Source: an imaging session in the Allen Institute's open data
# Some inhibitory neurons in visual cortex take half a minute to catch up with a running mouse

When the mouse in this session stopped running, most inhibitory neurons in its visual cortex quietened within a few seconds. A much smaller set, lying near the cortical surface, then became active, but slowly: these cells needed about 16 seconds to get halfway to their resting activity. They were also slow to fade when the mouse set off again. Each run opened with a surge of activity, as the majority overshot and the minority lingered, and closed with a lull, with neither set active.

The same cortex also had a quicker switch. In the still mouse, the interneurons answered each flashed image with three beats at about 4 Hz, the last arriving well after the screen had gone blank. That last beat vanished as soon as the mouse ran. Both effects were easy to see because the mouse had all but abandoned its task, and spent the hour alternating between long runs and long rests in front of the same stream of pictures.

## The circuit and the experiment

Inhibitory interneurons control when and how strongly the excitatory cells of the cortex fire. Parvalbumin cells inhibit cell bodies, somatostatin cells inhibit dendrites, and VIP cells mainly inhibit other interneurons. Neurogliaform cells and their relatives, common in the outermost layer, inhibit the tips of dendrites where feedback from other areas arrives.

Here a five-month-old female mouse expressed the calcium indicator jGCaMP8s in inhibitory neurons of all classes. Eight planes in primary visual cortex, 43 to 324 µm deep, were imaged about 11 times a second for 75 minutes. They span layer 1 and layers 2/3. They held 450 usable cells, leaving out noisy ones and possible second views of the same cell. The cells' molecular types are unknown here, so every type name below is a guess. Activity is given as the percentage by which fluorescence exceeds a cell's baseline.

For an hour, one of eight natural images flashed for 250 ms every 750 ms. An image repeated several times and then changed, and a lick after a change earned water. Occasionally a flash was omitted. Five minutes of grey screen came before and after, and a short film, played ten times, ended the session. In this protocol the session uses a second image set that the mouse has already met on earlier days.

The mouse caught only 3 of 347 changes, so these cells say nothing about successful decisions. It ran for 41% of the task hour. Over the whole session it made 23 bouts, lasting from 9 seconds to four and a half minutes.

## A superficial minority prefers rest

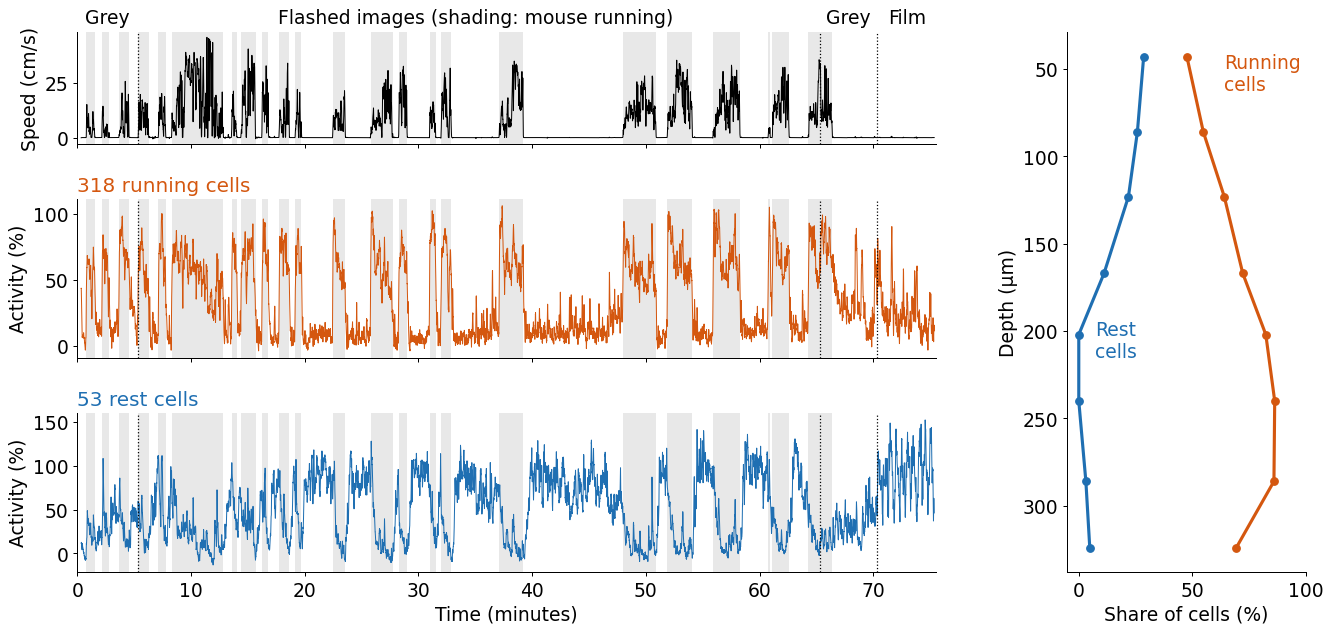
Running raised the activity of 318 cells (71%). These "running cells" averaged 11% during long rests and 55% during sustained running. Another 53 cells (12%) did the opposite, falling from 83% to 10%. Each cell's preference was stable between the first and second parts of the task (correlation across cells, 0.96).

The "rest cells" sat near the surface. They made up 25% of cells at 43–123 µm and 2% at 202–324 µm. Nineteen further cells, mostly deep, seemed to prefer rest only once the glow of the surrounding fibres was subtracted. Counting them too gives 26% against 8%.

Rest cells did not simply lie in patches of tissue that darkened. During running their uncorrected fluorescence fell by a median of 13% while the fibres around them brightened by 6%, and for two thirds of them the nearest recorded neighbour was a running cell.

Stillness alone did not fully activate them. With the mouse at rest, they averaged 95% late in the task, 35% on the grey screen that followed, and 92% during the film. The drop on grey occurred in 49 of the 53 cells. They also followed the film more faithfully than running cells did (median correlation between alternate showings, 0.74 against 0.47). They look like visually driven cells that sustained running shuts down, although the mouse may also have been more alert on the grey screen, where running cells averaged 31% despite the stillness.

Other work shows that running excites most interneuron classes during visual stimulation (Pakan et al., 2016). It also shows that some types prefer quiet states, including parvalbumin basket cells, one neurogliaform subtype and a putative layer 1 VIP type (Bugeon et al., 2022). Their depth makes the last two the natural candidates for the rest cells.

## The handover is fast on one side and slow on the other

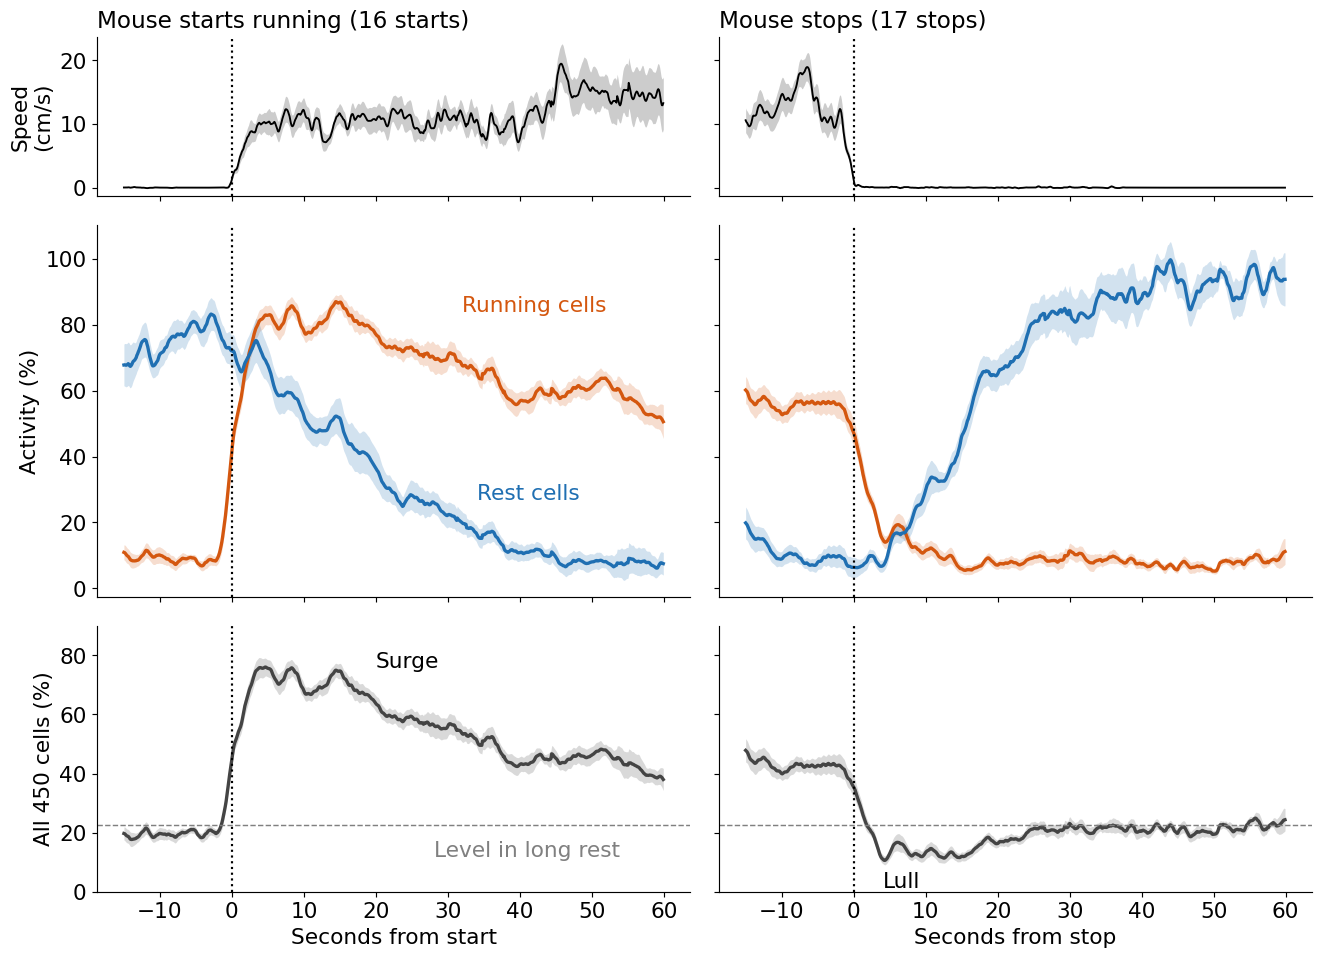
Running cells began to rise about 1.5 seconds before the mouse got under way, around the time of the first slight movements of the wheel. As a group they were halfway up by the start of the run, and halfway down 1.6 seconds after its end.

Rest cells were about ten times slower. They took 17 seconds to fall halfway after a start (95% interval, 10–21 seconds) and 16 seconds to rise halfway after a stop (15–17 seconds). They climbed late after all 17 well-isolated stops. Lingering calcium signal may explain about half of the delay in the fall, but little of that in the rise: estimates of firing that discount it gave 9 and 14 seconds. The same cells could rise quickly, doubling their activity within four seconds of the start of the film.

The cells kept a fixed order. After a stop, the earliest tenth of rest cells were halfway up within 9 seconds, and the latest tenth needed more than 23. That order repeated between alternate stops (rank correlation, 0.89). Running cells had an equally repeatable order at starts (0.87), packed into about four seconds. Those in the top plane and the two deepest planes came first, and those at 86–202 µm followed about 1.5 seconds later.

The timing argues against the simplest circuit, in which running cells directly hold rest cells down. Fast synaptic inhibition would silence rest cells as soon as running cells fired, and release them as soon as they stopped. Instead both groups were highly active for the first several seconds of a run, and both were quiet just after it.

A slow chemical signal fits better. Axons that release acetylcholine in the cortex stay active throughout locomotion and decline slowly afterwards, whereas noradrenaline axons fade sooner (Reimer et al., 2016). Interneuron types that prefer quiet states express more of the inhibitory receptors for acetylcholine (Bugeon et al., 2022). My guess is that acetylcholine, acting through such receptors, gradually shuts the rest cells down and only gradually lets them go. No transmitter was measured here.

## Runs open with a surge and close with a lull

Averaged over all cells, activity was 71% between 2 and 12 seconds into a run, and 42% after 45 seconds. This decline appeared in 90% of cells and in all 13 bouts long enough to show it. Running cells supplied about three fifths of it and rest cells only a fifth. The mouse was not slowing down: its mean speed rose from 10 to 18 cm/s between those periods. Two of the three bouts on the opening grey screen also began with a clear surge.

Between 4 and 14 seconds after a stop, average activity was 14%, below the 23% of a long rest. The lull followed all 11 stops that led into a long rest. It came from the rest cells and from cells with no clear preference; running cells as a group did not undershoot.

Rest cells seem to be the extreme case of something widespread. Current running, with an allowance for drift, predicted 33% of the average cell's second-to-second variation in bouts not used for fitting. Adding a fading memory of past running raised this to 43%, and the best memory had a time constant of 16–20 seconds. Past running lowered activity in 284 cells, including 172 running cells, and raised it in only 29. Many interneurons thus behave as if they receive a fast push and a slow brake, with the balance deciding whether they prefer running or rest. Even the rest cells rose at the start of all three runs on the opening grey screen.

The brake may not be one process. In running cells it could be adaptation, or a waning of the arousal that launched the run. Part of it could also be optical, because widening blood vessels dim fluorescence (Yogesh et al., 2025). Over a run, the median cell dimmed by 13% and its surroundings by 9%, so a shared dimming could explain much of the decline in a typical cell. It cannot explain the rest cells, which were 20% dimmer in the lull than in long rest while their surroundings were only 5% dimmer.

## At rest, each image sets off three beats

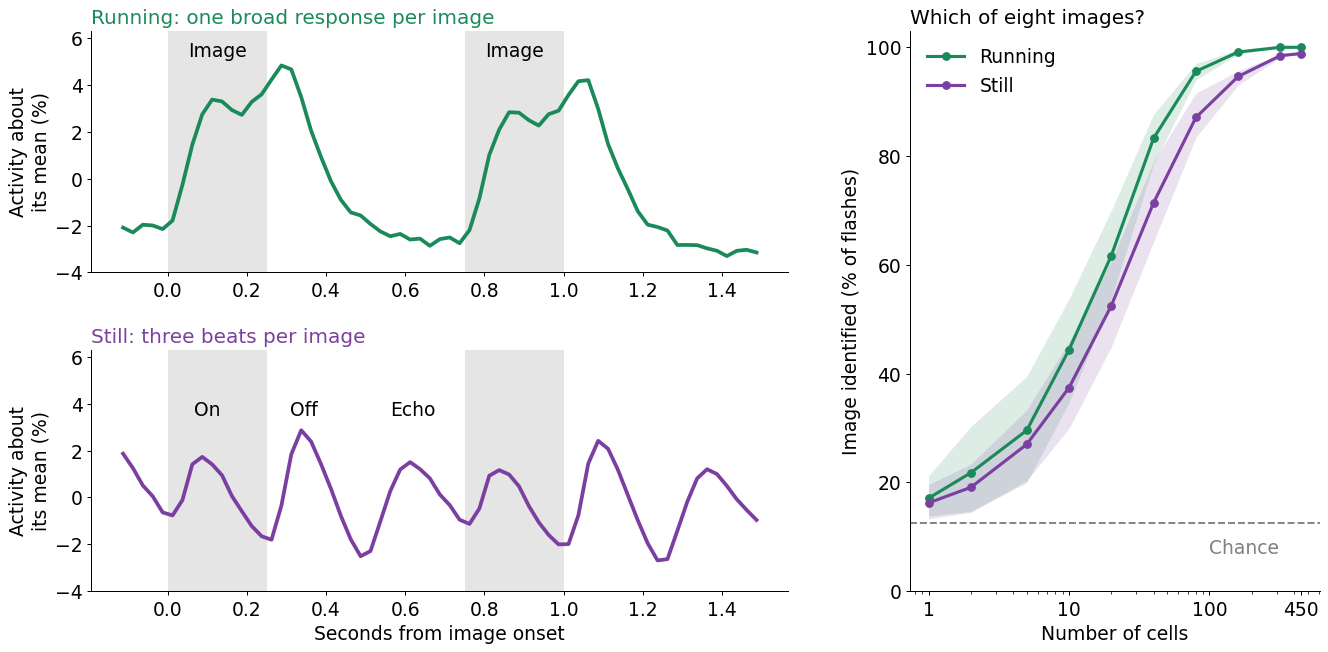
During running, the population gave one broad response to each flash, with two shallow humps. It began within about 50 ms, peaked just after the image vanished, and decayed through the grey gap.

In the still mouse that response broke into three beats, each a few percent high, peaking about 95, 345 and 620 ms after image onset. The first follows the image's appearance and the second its disappearance. The third is an echo, arriving 370 ms after the last change on the screen. It was detectable in at least 271 cells (60%) at rest, against 15 (3%) during running. It was larger at rest than during the preceding run in all 18 pairs that could be compared.

The beats were nearly synchronous: nine in ten echoing cells kept time within a window of about 50 ms. They were about twice as large at 324 µm as in the upper planes. Running cells and rest cells both took part. The surrounding fibres beat too, but in over two thirds of cells the echo added more light in the cell body than around it, so it was not merely stray light from them.

The rhythm did not sustain itself. When a flash was omitted, no fourth beat appeared in the average. On the long grey screens, fluctuations at 3–5 Hz were less than half as large. Nor did the rhythm need a steady train of flashes, since the first image after an omission produced an echo about one and a half times the usual size. The circuit behaves like a damped bell that has to be struck each time.

The echo followed behaviour more promptly than the rest cells did. It vanished within two seconds of a start, while they were still highly active. After a stop it came back in two stages. It reappeared within four seconds, when rest cells were still near their minimum, but had only about a third of its full size for the first eight. It was nearly complete by 15 seconds, when they were about halfway up. From flash to flash its size was unrelated to their activity (correlation, −0.04). The echo and the rest cells therefore seem to mark separate parts of the shift between running and rest.

Visual stimuli are known to evoke 3–5 Hz oscillations in mouse visual cortex (Einstein et al., 2017), and such rhythms have been tied to the loop between cortex and thalamus (Nestvogel and McCormick, 2022). My guess here is a thalamic rebound that arousal suppresses, which would suit the larger beats nearer the layer that receives thalamic input. A 250 ms flash lasts exactly one cycle at 4 Hz, so its onset and offset may push the loop in step. With only one flash duration, a resonance cannot be told apart from a single delayed response to the image ending.

## The interneurons registered changes that drew no lick

The cells told the images apart well (right-hand panel above). On repeated flashes not used for training, 40 randomly chosen cells identified which of the eight images was showing 83% of the time during running and 71% at rest. Chance is 12.5%. Eighty cells reached 96% and 87%, and the whole population reached 99% or more in both states.

That near-perfect score benefits from calcium building up over repeats of an image. The increment added by a single repeat gave 91% during running but only 54% at rest. Running enlarged the differences between image responses by about two thirds and did not reduce the noise, which points to a rise in gain. Accuracy also dipped during the lull: from 40 cells it was about 15 points lower in the first 15 seconds after a stop than later in the same rest, with a deficit after 9 of 11 stops.

A change of image doubled the mean response during running, and enlarged the responses of 223 cells (150 at rest). The population distinguished a change from the preceding repeat 88% of the time during running and 82% at rest, against a chance level of 50%. Fresh input escaping adaptation would be enough to explain this. The mouse's failure to lick was not for lack of a signal in its visual cortex. Changes even reached its behaviour: when running, it briefly slowed by about 3 cm/s after them, against 0.6 after a repeat, most clearly early in the task.

Behaviour took far fewer cells to read than images did. Five random cells told running from stillness 94% of the time, against 55% for always guessing stillness. The whole population also revealed how long ago the mouse had started or stopped, with a median error of about 2.5 seconds over the first half minute. A constant guess erred by 7.5 seconds. Running cells alone did as well, so slow change was not confined to the rest cells.

## A missing image previews the end of the images

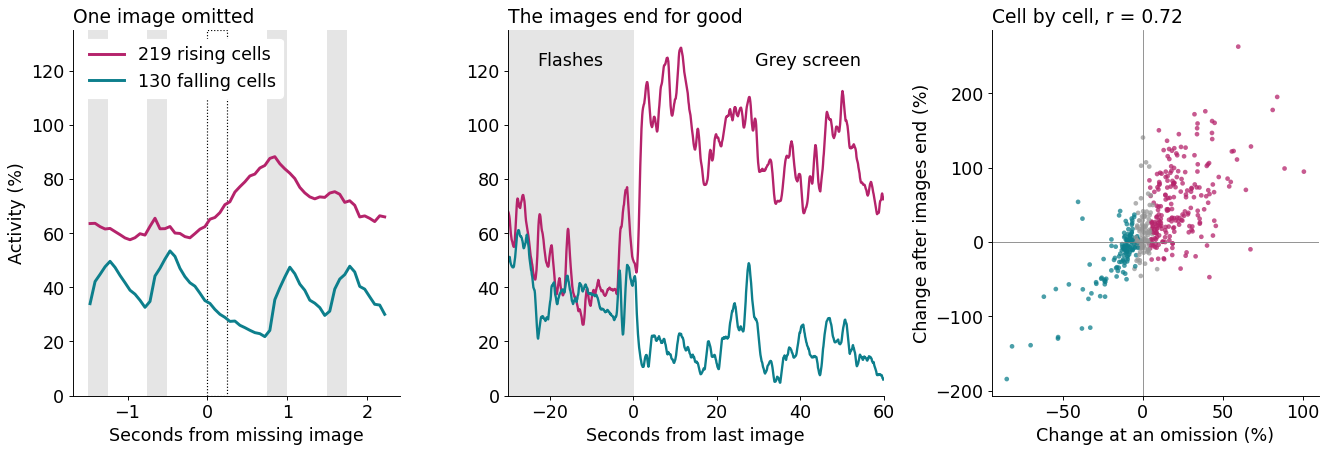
When a flash was omitted during running, 219 cells rose above their usual course and 130 fell below it. Rising cells made up 71% of the population at 43–123 µm and 32% at 202–324 µm. Their ramp began about 0.2 seconds before the image was due, as it did before ordinary flashes, and continued until the next image cut it off. VIP cells are known to ramp like this among familiar images (Garrett et al., 2020), though so large a group probably includes other types.

State changed this response as well. At rest, the superficial cells' average rise was a third as large. About as many cells rose (215), but only 146 rose in both states.

The flashes happened to end in the middle of a run, which gave in effect an endless omission. Within about two seconds the rising cells doubled their activity, from 49% to 103%, and they still averaged 84% between 30 and 60 seconds later. The mouse also slowed from 32 to 12 cm/s, but other sharp slowdowns did not raise these cells. Each cell's response to a single omission predicted its response to the ending (correlation, 0.72; other minute-long stretches of running gave at most 0.54).

A rise that starts early and lasts a minute is hard to read as an error signal for one missing picture. It suggests that each flash holds these cells down and that they recover whenever the flashes pause, much as Huang et al. (2026) concluded for ramps in passively viewing mice. One result resists that account. On the grey screen before the task, the same cells were no more active than during comparable running with flashes. Their rise at the end may therefore be a rebound from an hour of stimulation, or a reaction to the screen going quiet, and it was seen only once.

The mouse itself reacted to omissions. It slowed by 5.1 cm/s after them, against 0.7 after an ordinary flash. Slowing does not account for the ramp, which was nearly as large when the mouse kept its pace.

## What this adds up to

In this one mouse, "running" and "still" were too coarse to describe the inhibitory neurons of visual cortex. They passed through four conditions: a surge, sustained running, a lull, and a settled rest in which a superficial group became strongly active. In an animal that never paused for more than ten seconds, that group's preference for rest could easily be missed.

Excitatory cells were not recorded, so the consequences remain a guess. If the rest cells inhibit dendritic tips, the seconds after a run may be a window in which feedback reaches visual cortex with unusually little opposition. Whether the slow timing comes from the cells' own receptors or from a slow change in arousal across the brain is still open, because no measure of pupil size was available.

